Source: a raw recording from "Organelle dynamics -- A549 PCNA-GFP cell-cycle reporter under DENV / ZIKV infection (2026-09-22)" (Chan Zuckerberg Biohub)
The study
A549 human lung adenocarcinoma cells with endogenously tagged PCNA-GFP, a cell-cycle reporter of S-phase replication foci, were left uninfected (well C2) or given dengue (C3) or Zika virus (C4), both at MOI 5, and imaged in 3D on the mantis label-free and light-sheet microscope; 70,000 cells were seeded per well. The collection records organelle dynamics during infection.

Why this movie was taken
It is one of 28 fields of the dengue well, not chosen for what it shows; it may be uneventful. Left: PCNA-GFP fluorescence (white). Right: label-free phase of the same field, one plane. No channel reports which cells are infected. 91 frames, 30 min apart, from 3 to 48 h after infection; virus was added before filming. Scale 0.227 µm per pixel. Fluorescence is a projection that may not span the cells' whole depth, reduced in size, at fixed contrast with gamma 0.55; the brightest parts can saturate. Bleaching, drift and focus are uncorrected. Fields of one well may overlap, so they are not independent replicates.

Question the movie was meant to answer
How do PCNA signal and pattern, cell division, cell shape and cell survival behave over time in a dengue-exposed culture, compared with uninfected and Zika-exposed wells?

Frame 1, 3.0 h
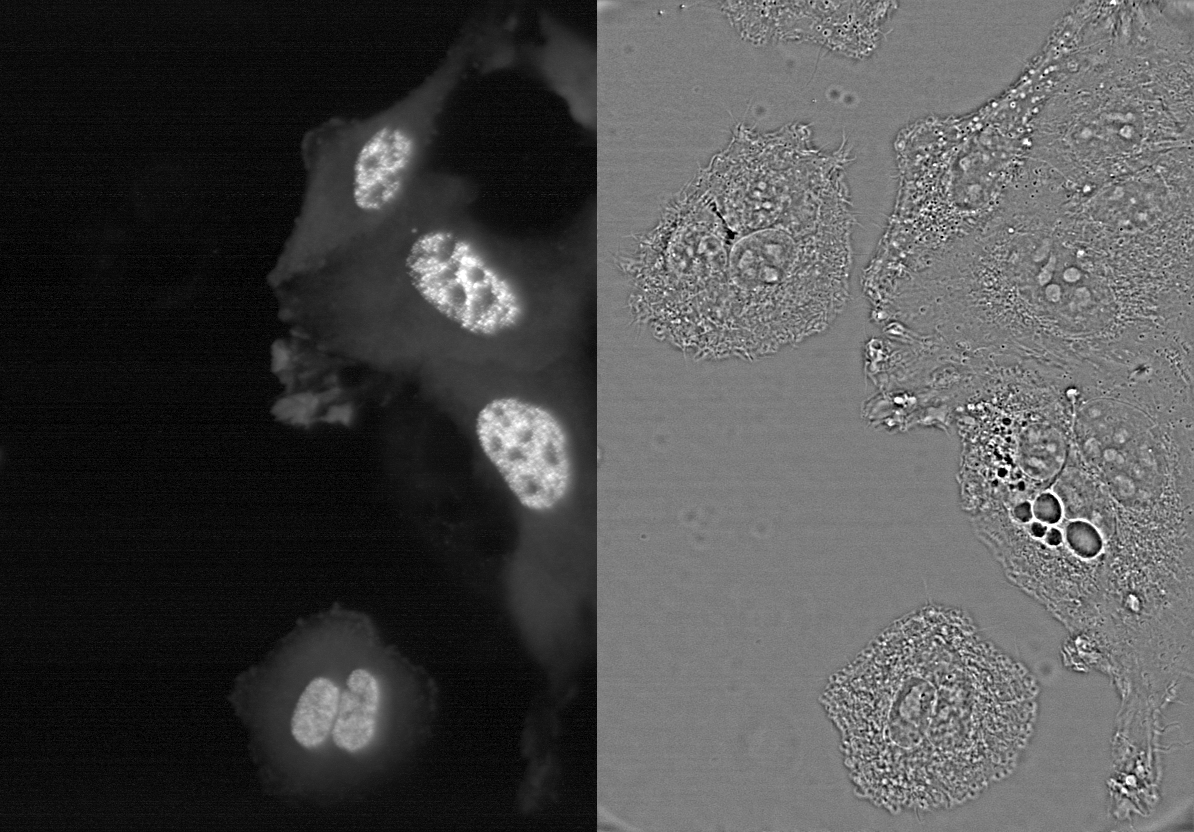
These are A549 lung adenocarcinoma cells, whose tagged PCNA is the sliding clamp that holds DNA polymerase on its template. PCNA is diffuse in the nucleus in G1 and G2. During S phase it gathers at replication sites, fine and numerous early, around nucleoli and the nuclear rim midway, and in fewer, larger clumps late. Dengue, by contrast, copies its RNA on remodelled ER membranes in the cytoplasm, so any effect on the clamp would be indirect, through host growth, stress or death.

At 3 h, other work would place the virus around entry and first translation, so what is visible now is best taken as a baseline; nothing identifies infected cells. Three nuclei in the spread island are probably replicating DNA, since their PCNA is densely granular and excluded from nucleoli. Apart from them lies an isolated tagged pair of nuclei inside one outline, with smoother, dimmer PCNA in both, suggesting G1 or G2, although very fine foci could be blurred by projection. The pair could be one binucleate cell or two tightly pressed cells whose shared border is not resolved.

Several cells lack detectable PCNA-GFP, including a cluster of nuclei within one outline beside the island and a neighbour packed with large vacuoles. They probably do not carry or express the tag, so their cycle cannot be read. All cells remain attached and spread, and none is rounded for mitosis.

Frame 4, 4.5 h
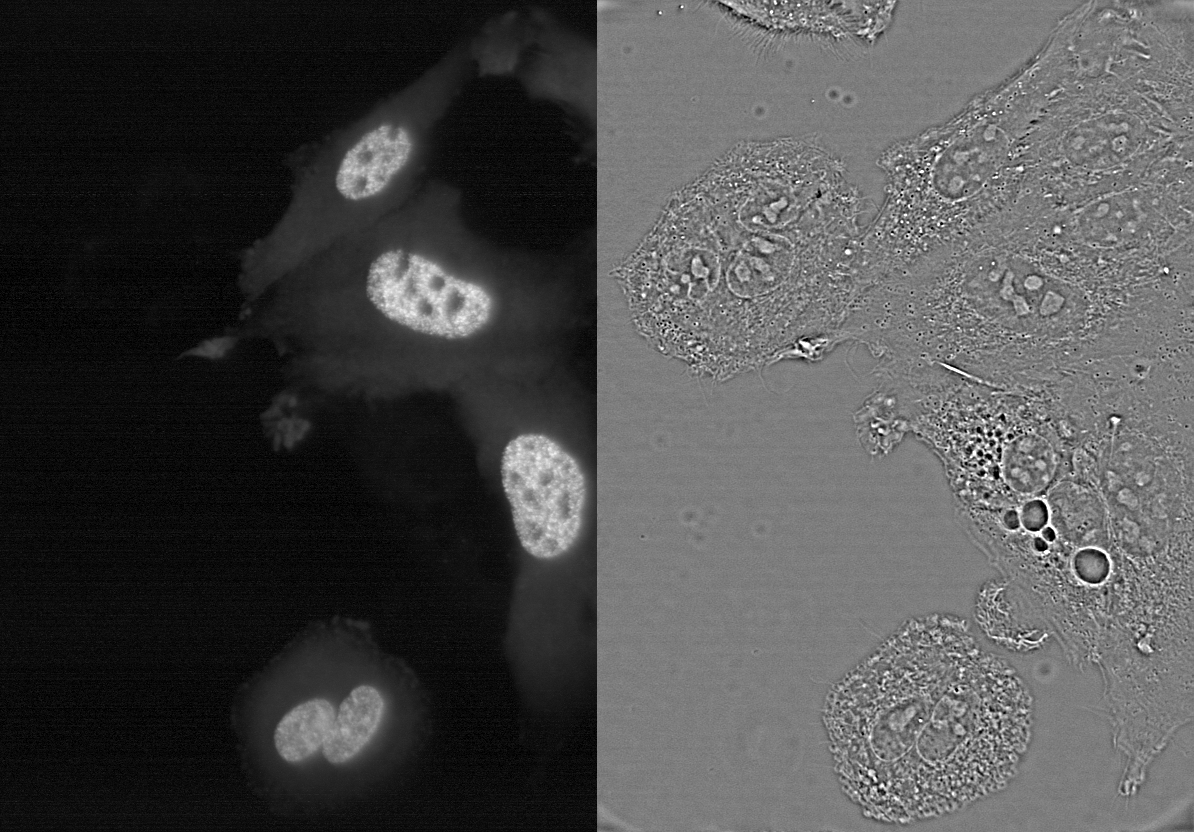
The three tagged island cells are probably still replicating DNA, since their PCNA stays granular and excluded from nucleoli. Its texture becomes finer and more even, especially in the upper nucleus, which also dims. That is not the coarsening expected in late S, so a shift in focus, projection or bleaching may contribute, and a step between S-phase stages can't be called. The isolated pair's two nuclei pivot from side by side into a V and look slightly more mottled. That could be an approach to S phase, but it is too faint to count as entry.

The clearest change is motility. The untagged cluster and the island close their gap by 3.5 h and then broaden their contact, while the island's leading edge exchanges broad ruffles for a narrow protrusion. Such turnover probably reflects actin-driven membrane remodelling; diffuse cytoplasmic PCNA-GFP merely fills the thicker folds. The large vacuoles shift within their cell, but were there at 3 h. No cell divides or dies, and nothing here points to dengue.

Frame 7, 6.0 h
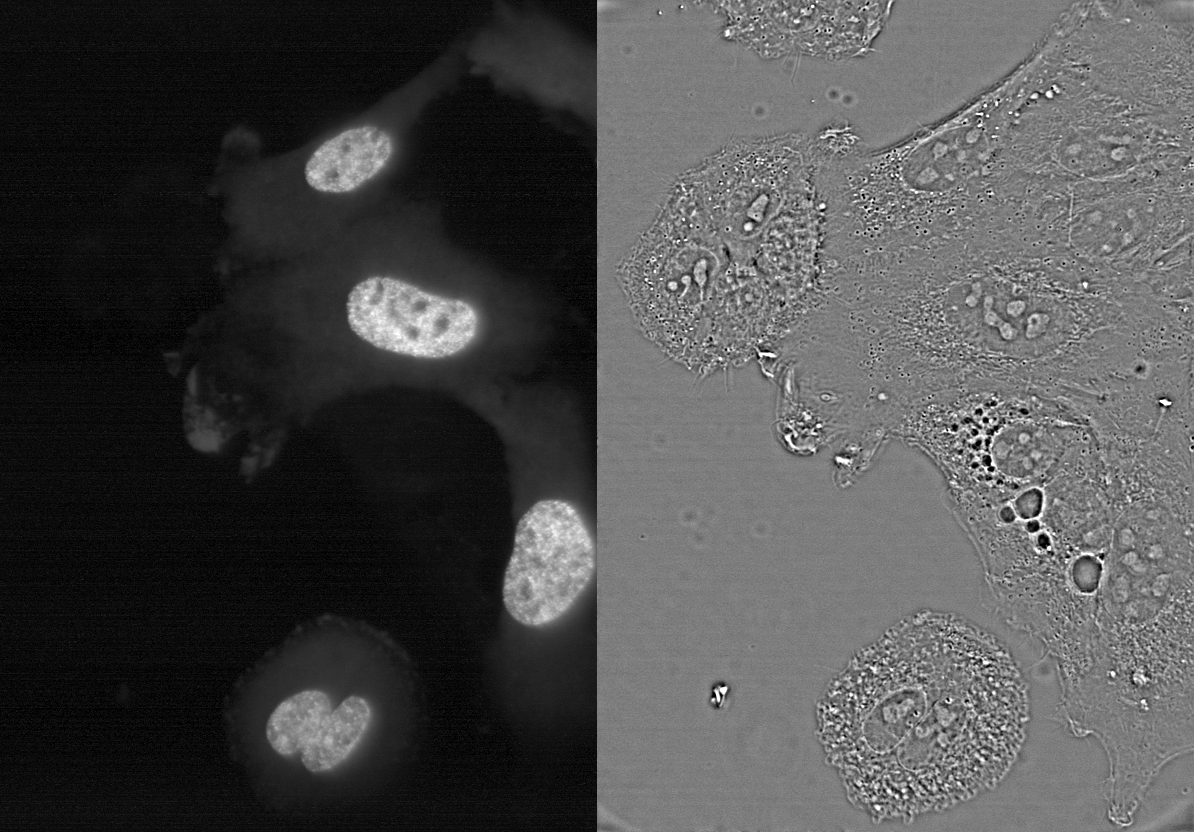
A cell in the untagged cluster beside the island probably enters mitosis. By 5.0 h its nucleus has lost clear nucleoli and turned coarsely textured, consistent with chromatin condensing in prophase. By 5.5 h it has drawn in to a sphere with fine, retraction-like fibres around it, as cells do when cortical tension rises and adhesions are released. A dying cell could also round up, but the preceding nuclear change favours mitosis.

At 6.0 h the sphere is gone from this plane and no daughter nuclei can be identified, so the cell may have respread or may lie above focus. The cluster's two other nuclei stay flat and in interphase while this one rounds, so the cluster holds at least two cells.

PCNA in the three island nuclei remains finely granular without late-S clumps, so replication probably continues. The isolated tagged pair's nuclei press closer, still without clear foci. The island's lamella pushes forward with large ruffles. None of this identifies a dengue effect.

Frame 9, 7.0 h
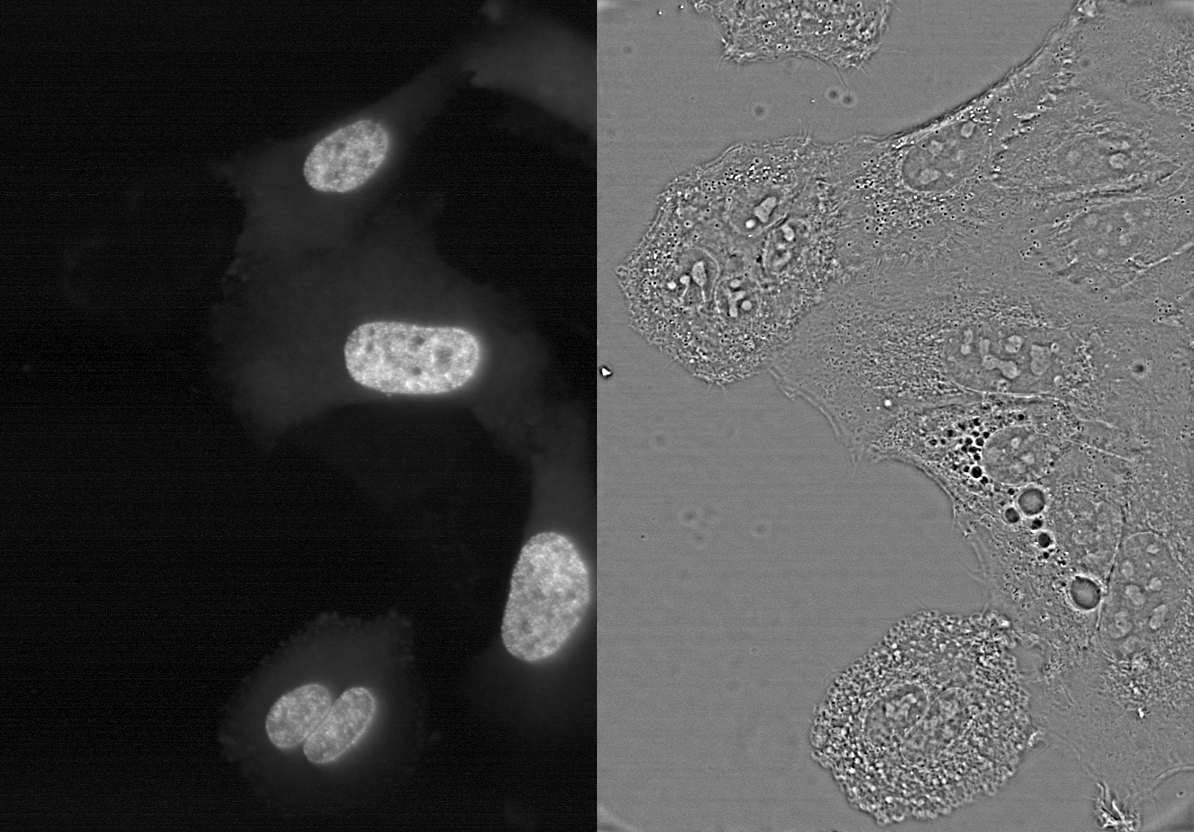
The mitosis near the island now looks complete. Two extra nuclei with distinct nucleoli appear within the untagged cluster at 6.5 h and are clearer at 7.0 h, beside the two that stayed in interphase. These are probably the daughters of the rounded cell, respread with nuclear envelopes and nucleoli rebuilt, which makes death an unlikely reason for the earlier rounding. All four nuclei lie within one outline with no clear furrow or boundary, so whether the daughters separated can't be told.

The island cell behind the large ruffles loses them by 6.5 h, leaving a flatter, smoother lamella that joins the cluster. Its nucleus shifts backward and loses its indentation, probably as cytoskeletal forces rebalance. Its PCNA remains granular, with no late-S clumps, so continued replication is likely but its stage is uncertain.

The isolated pair's nuclei resolve into two ovals pressed flat together, faintly mottled but without clear foci. As before, nothing points to dengue.

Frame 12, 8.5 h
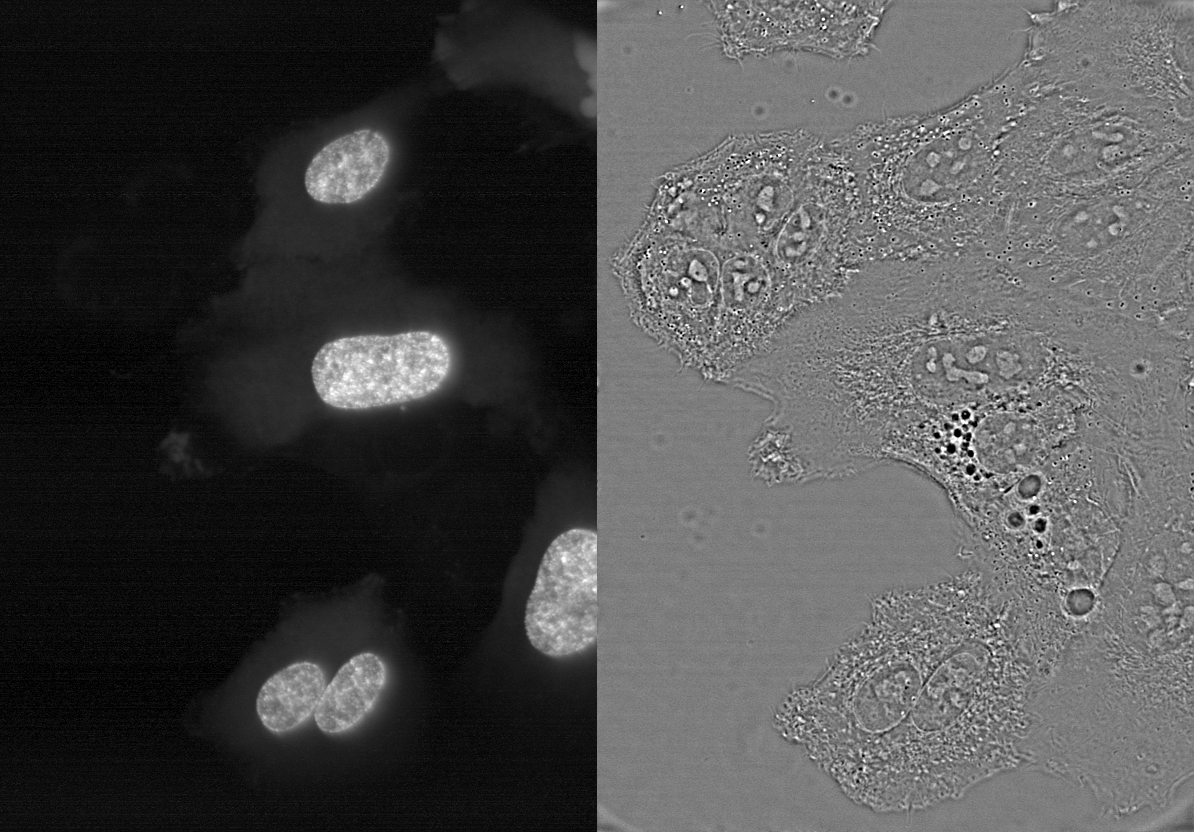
The isolated tagged pair is spreading and flattening. Its thick, granular cytoplasm thins, both nuclear outlines sharpen, and by 8.0 h a narrow extension has reached the vacuolated neighbour. Its nuclei open from a long pressed face to a small contact and look broader, probably because the flattening cytoplasm compresses them. Their PCNA is more speckled, with bright points at the rim, so early S phase is possible; the thinner cytoplasm would also sharpen existing texture, so entry remains unproven.

The central island nucleus stays densely granular, consistent with continued replication. Its PCNA-poor nucleolar gaps fade by 8.5 h, but nucleoli remain distinct in phase, so they have not disassembled for mitosis; signal above or below them may be filling the gaps. At this cell's edge, a ruffled protrusion forms by 7.5 h and persists.

The untagged cluster flattens against the upper tagged cell. Its four clear nuclei still lack an obvious boundary between them, leaving cytokinesis unresolved. No cell rounds or dies, and nothing identifies a dengue effect.

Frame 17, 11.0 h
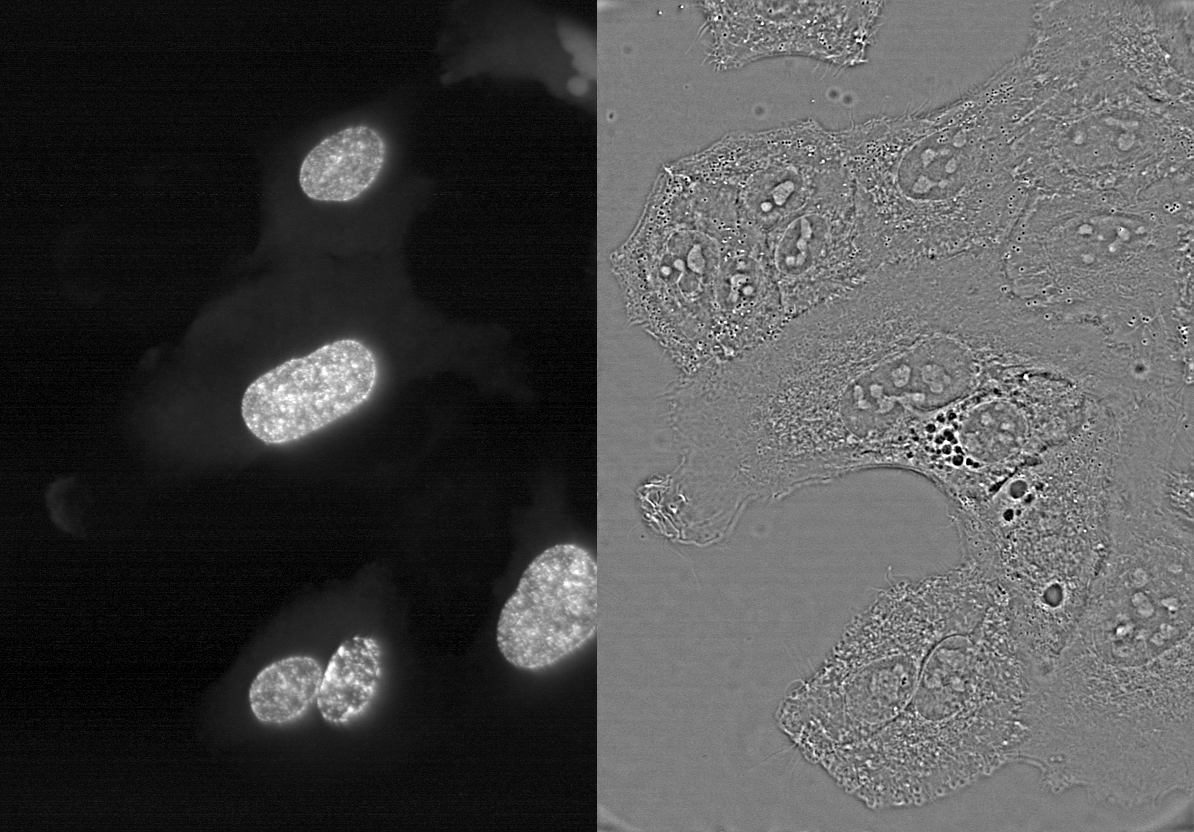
One of the paired tagged nuclei is now clearly in S phase, and the two are out of step. PCNA in the nucleus nearer the vacuolated cell sharpens from 9.5 h and gathers into large bright clumps by 11.0 h, a mid-to-late S pattern. Its partner stays dimmer and finely mottled, perhaps in early S. In other work, nuclei sharing cytoplasm usually replicate nearly together, and a thin line now runs between these two, extending beyond both. The pair is therefore more likely two tightly pressed cells, perhaps sisters, although asynchronous nuclei in one cell remain possible.

The central island cell is migrating into the open gap: its ruffles collapse by 9.0 h and re-form, and by 11.0 h a longer, ruffle-tipped protrusion leads, while its nucleus tilts and moves forward. Its PCNA foci look crisper but not clumped, so replication probably continues. No cell rounds or dies, and replication continuing in these cells neither shows nor excludes infection.

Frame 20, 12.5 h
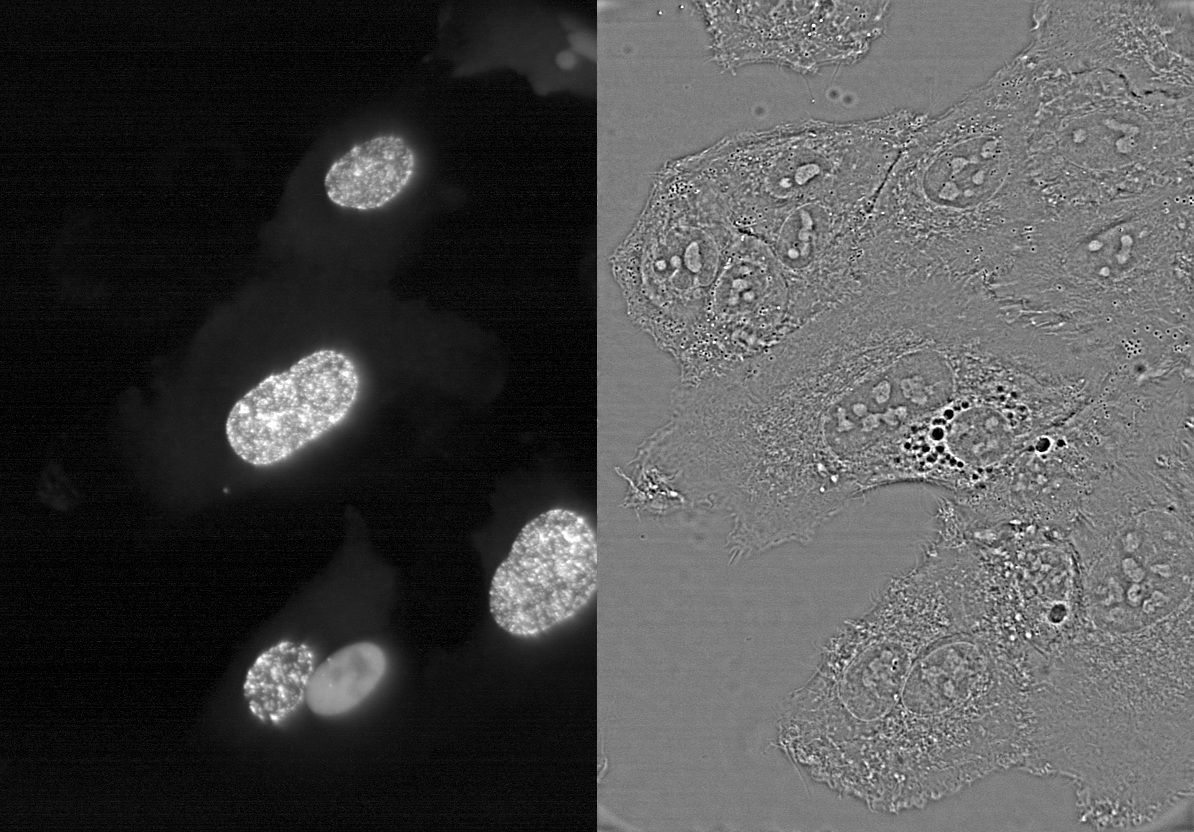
The leading nucleus of the tagged pair finishes S phase. Its PCNA clumps into large foci by 11.5 h, then turns almost uniform by 12.0 h, with only a few points left and dim gaps at nucleoli. The clamp has probably been unloaded as the last late-replicating DNA was copied, placing this nucleus in G2. Its partner acquires coarse clumps by 12.5 h, resembling the leader at 11.0 h, so it lags by roughly 1.5 h. The thin line between them fades, weakening my case for two cells; sister cells or an asynchronous binucleate cell both remain possible.

The untagged vacuole-bearing cell beside them probably divides. It rounds at 11.5 h with radiating retraction fibres, just after its nucleoli faded, and is flat again by 12.0 h with its large vacuoles parted. By 12.5 h one nucleus with nucleoli lies beside the lower vacuole and fainter nucleoli beside the upper ones, where a single nucleus lay before, so its daughters seem to have inherited the vacuoles between them. The central island nucleus stays in S phase with sharper foci, while its cell replaces the long protrusion with a broader front. Nothing identifies infection.

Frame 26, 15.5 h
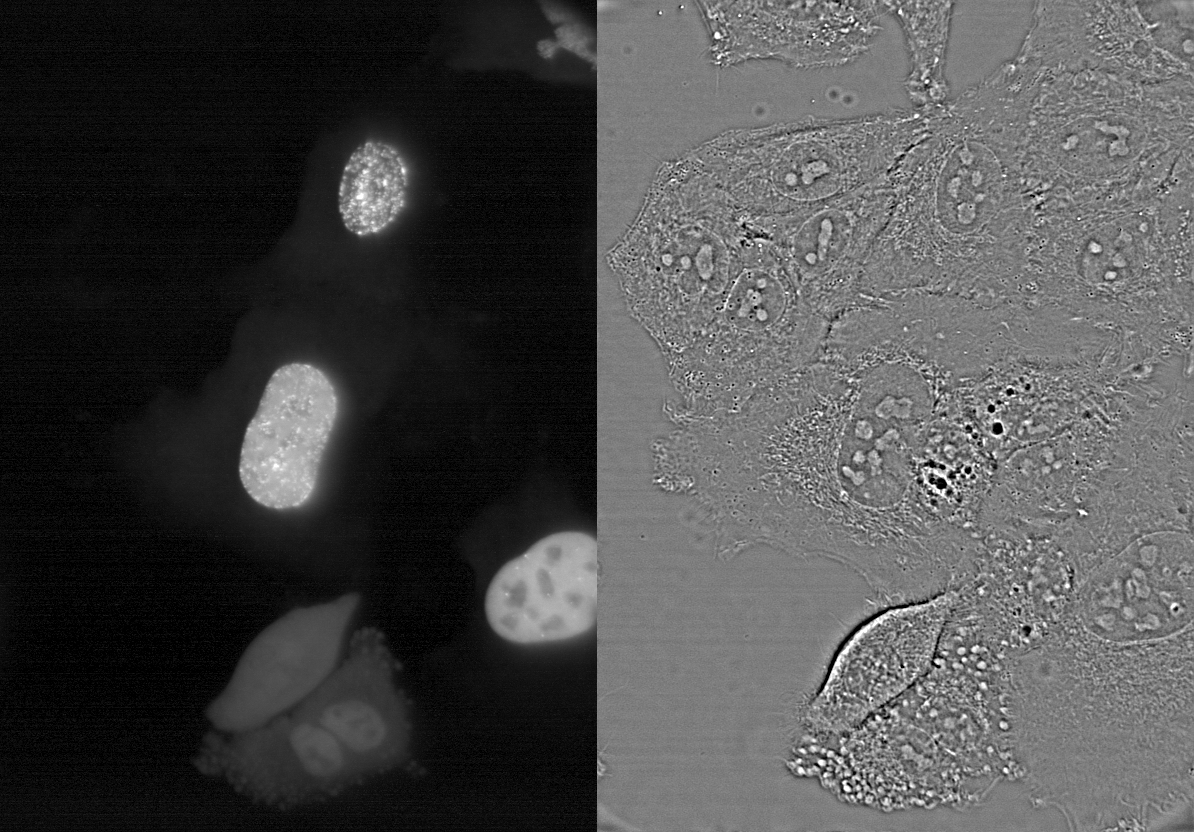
The tagged pair proves to be two separate cells: only the leader enters mitosis at 14.0 h, while its partner keeps an intact G2 nucleus. In the leader, PCNA spreads through the rounded cell as the nuclear envelope breaks down, leaving a faint dark band, probably the metaphase plate. Two daughters appear by 14.5 h and respread with marginal blebs; by 15.5 h they have rebuilt nuclei with nucleoli, favouring mitotic exit over apoptosis. The partner finishes S phase by 13.5 h and contracts into a spindle shape at 15.5 h, its PCNA now cell-wide, so it is entering mitosis. Both spent roughly 2 h in G2.

The large nucleus near the vacuolated cells passes from coarse late-S clumps to nearly uniform PCNA by 15.5 h, entering G2. The central nucleus also seems to reach the end of S phase: its foci are coarsest and brightest at 13.0-13.5 h, then mostly clear by 15.5 h, leaving scattered points inside and at the rim. The upper nucleus smooths and then regains foci; focus may contribute, so it is not staged. The vacuole-packed island cell rounds, then probably divides, its vacuoles now scattered in two groups. Cycling continues, whatever the infection status.

